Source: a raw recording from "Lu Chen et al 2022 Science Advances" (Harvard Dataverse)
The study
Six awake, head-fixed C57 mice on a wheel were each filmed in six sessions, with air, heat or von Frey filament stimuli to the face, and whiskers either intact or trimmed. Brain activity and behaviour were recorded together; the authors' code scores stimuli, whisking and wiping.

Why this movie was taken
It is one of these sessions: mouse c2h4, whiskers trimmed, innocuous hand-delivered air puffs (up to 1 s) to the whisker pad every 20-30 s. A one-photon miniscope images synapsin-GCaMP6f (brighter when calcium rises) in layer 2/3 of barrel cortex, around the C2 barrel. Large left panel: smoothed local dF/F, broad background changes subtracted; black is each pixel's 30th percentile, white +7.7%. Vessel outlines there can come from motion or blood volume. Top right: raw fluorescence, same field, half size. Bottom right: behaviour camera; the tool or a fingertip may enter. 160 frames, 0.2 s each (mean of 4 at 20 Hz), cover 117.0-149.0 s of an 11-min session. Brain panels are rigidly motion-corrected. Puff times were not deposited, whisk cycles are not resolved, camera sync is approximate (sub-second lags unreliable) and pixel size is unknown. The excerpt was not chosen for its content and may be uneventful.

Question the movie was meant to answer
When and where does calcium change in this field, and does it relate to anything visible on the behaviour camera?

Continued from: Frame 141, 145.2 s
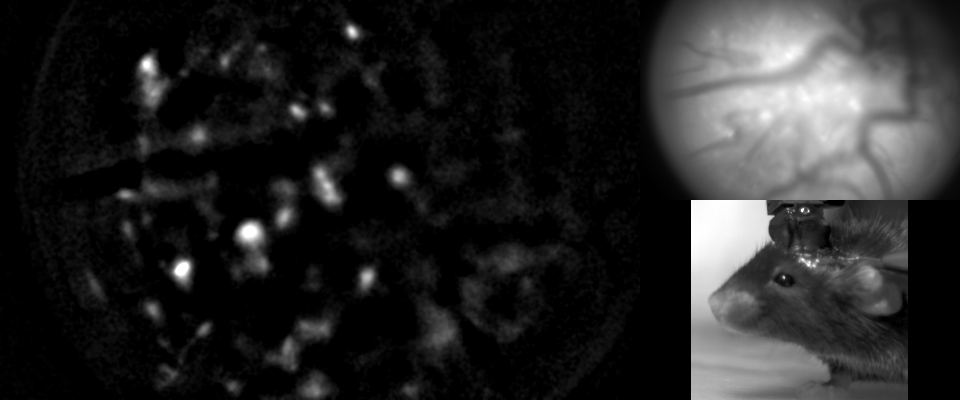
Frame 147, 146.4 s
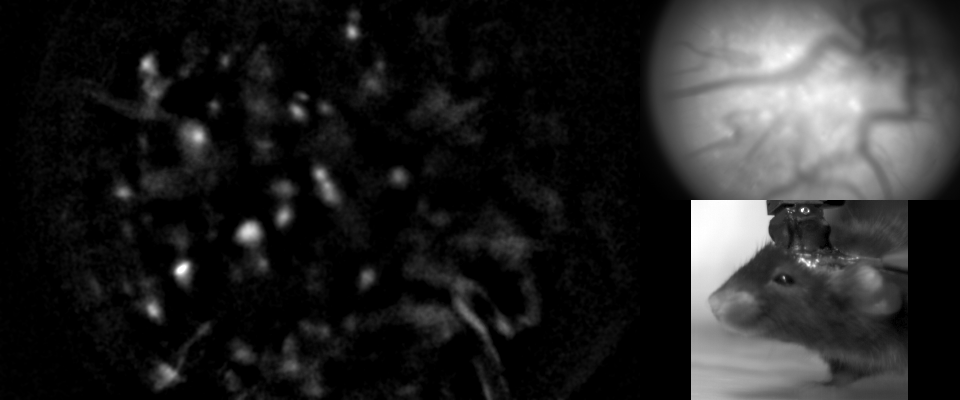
The second late ensemble winds down unevenly as barrel cortex adds one brief burst and sustains another local source. The round cell drops below the display's ceiling from about 145.6 s and keeps dimming slowly, while the isolated central cell and the lower-vessel cell fade further. This is slower than GCaMP6f decay after a short burst should be, so the round cell probably still fires at a falling rate. The focal cell looks near the ceiling only because the display clips it; its raw signal falls by about a third over this interval.

Below the focal cell, a source re-brightens from 145.2 s, peaks near 145.6-145.8 s and then declines, indicating fresh calcium entry. It lies to the other side from the focal cell's earlier companion, which keeps fading, so it is a different cell that had shown a smaller peak near 144.4 s. The source just above the long vessel brightens over the same period and persists. With no object in view and the mouse quiet, ongoing recurrent activity is a likely drive.

Sharp vessel-edge bands return at lower right from about 145.8 s, then at upper left, as the vessels narrow past their usual width. The mouse's eye looks narrower and its foreleg shifts by 146.4 s, too late to explain these changes.

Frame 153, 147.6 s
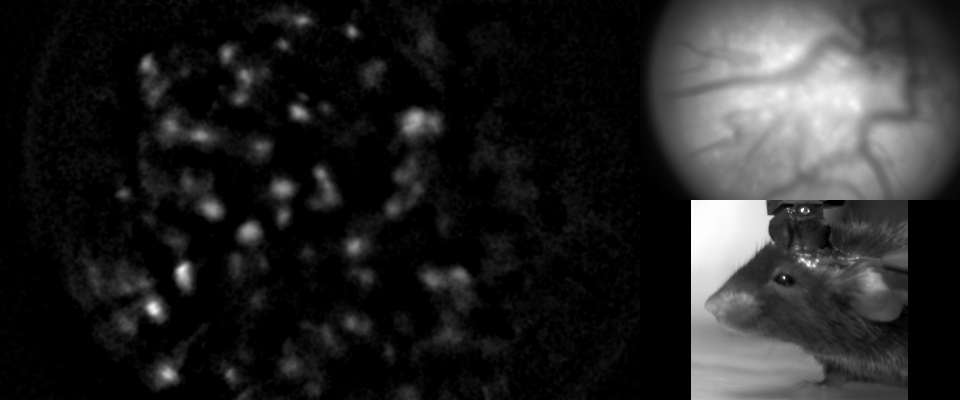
Barrel cortex recruits another broad ensemble, again without a puff in view. The mouse moves its ear by 146.6 s, its snout shifts slightly forward by 146.8 s, and its narrowed eye widens again. The lower-right vessel-edge bands then collapse by 147.0-147.2 s, and compact sources rise together: a close pair on the right above the isolated central cell, a spot below that cell, one to the left of the round cell, and several toward the top edge. Most climb through 147.6 s, suggesting repeated firing.

This repeats the sequence near 132 s, strengthening movement or arousal as sufficient companions of these ensembles, although sync and unresolved whisking leave the cause open. The curved chain and hooked pair on the right lie near large vessels, so haze or blood volume may inflate them.

Meanwhile the round cell and focal cell dim, but the source below the focal cell flares anew from about 147.4 s, so activity is being redistributed rather than uniformly scaled.

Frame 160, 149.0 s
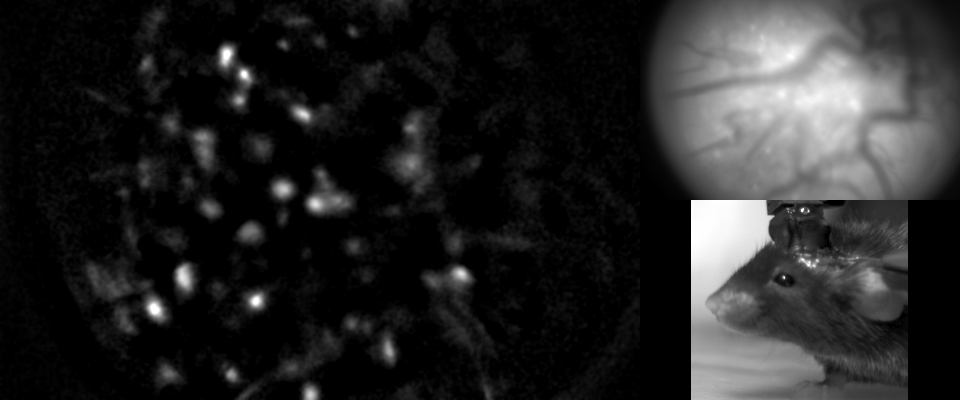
Barrel cortex splits its latest ensemble into cells that keep firing and cells that drop out. A new source below the round cell emerges by 148.0 s and climbs to the display's ceiling, while the left end of the nearby elongated pair and two close sources toward the top edge also rise through 149.0 s, suggesting repeated firing. The right-hand source beside the lower vessel peaks near 148.4-148.6 s, and another appears at the bottom edge by 148.8 s. Meanwhile the isolated central cell and the upper right-hand pair dim, so activity is again redistributed.

Vessel bands return by 148.0 s, strengthen to about 148.6 s and then fade partly, as after earlier movements, while the mouse holds still with its eye open.

Across the excerpt, broad ensembles followed both probable puffs by one to two seconds, but also followed movements without a visible puff. Arousal or movement is therefore a plausible shared drive, and a touch-specific response remains unproven.

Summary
In barrel cortex, touch signals from the face reach layer 2/3 through brainstem, thalamus and layer 4, and GCaMP6f reports the resulting bursts as calcium entry. Throughout 117.0-149.0 s, activity was sparse and kept changing: cells flared for about a second or stayed bright for several, while neighbours faded. A tool or fingertip approached at 120.2-121.6 s and again at 141.4-142.6 s, and each time the mouse blinked and moved its ear and foreleg, so puffs are probable. A left-hand patch brightened around the first approach. Around the second, raw fluorescence jumped about 8% across the field and a focal cell lit up. Broader ensembles then assembled at 122.4-124.4 s and 142.8-144.4 s and wound down unevenly over several seconds. Similar ensembles rose from about 132 s and 147 s with movements and no tool in view. After both blinks the large vessels darkened and widened by roughly a tenth to a fifth, peaking at 122.8 s and 143.5 s, with a smaller change at 132.5 s. This fits dilation and more blood, running alongside cellular firing.

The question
The movie answers this partly. When and where are fairly clear: calcium changes occur in scattered compact sources, mostly in the left and central field, with ensembles at 122.4-124.4, 132-134, 142.8-145 and 147-149 s. Bright points in the raw fluorescence support many of them. The relation to behaviour is suggestive. Two ensembles followed probable puffs and blinks by one to two seconds, and two accompanied ear, snout or foreleg movement without a visible puff. The focal cell rose after both approaches, about 1.2 s after the first object reached the pad and almost at once the second time, but it also flared at 135.9 s around an ear and body movement with no puff, so it is not touch-specific. The left-hand patch began before the object reached the pad. Movements at 127.9, 131, 135.3, 144.5 and 146.5 s, two trials, unseen airflow, unresolved whisking and approximate sync prevent a causal answer.

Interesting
First, the two late ensembles differ in membership: of about 18 and 26 bright sources, only four were shared, close to the three expected by chance. The earlier, smaller response reused at least two neighbouring cells, the focal cell and its lower companion. The round cell prominent at 144.2 s was already active at 136-141 s, so prior local activity may bias recruitment. Confidence is low with two trials; comparing overlap with shuffled data across the session would test it.

Second, a few cells outlast the blink greatly. The focal cell stays at the display's ceiling to about 146 s, but its unclipped raw signal plateaus only at 143.2-143.8 s and then takes over two seconds to halve, much like other cells in this field. Repeated or tapering firing is likely, but slow calcium clearance could contribute. Cell-attached recording or local silencing could separate them.

Third, vessel darkening follows body movement by about a second throughout the excerpt. I am fairly confident it is blood volume, because the vessels widen as they darken while the tissue's raw fluorescence changes little, and brief movements are known to dilate cortical vessels in awake mice [PMC8802326]. Another trimmed mouse, c2h1, shows the same darkening two to three seconds after each approach. Whether touch adds to the movement-linked part is open; pupil tracking with calcium-independent isosbestic or reflectance imaging could test it.

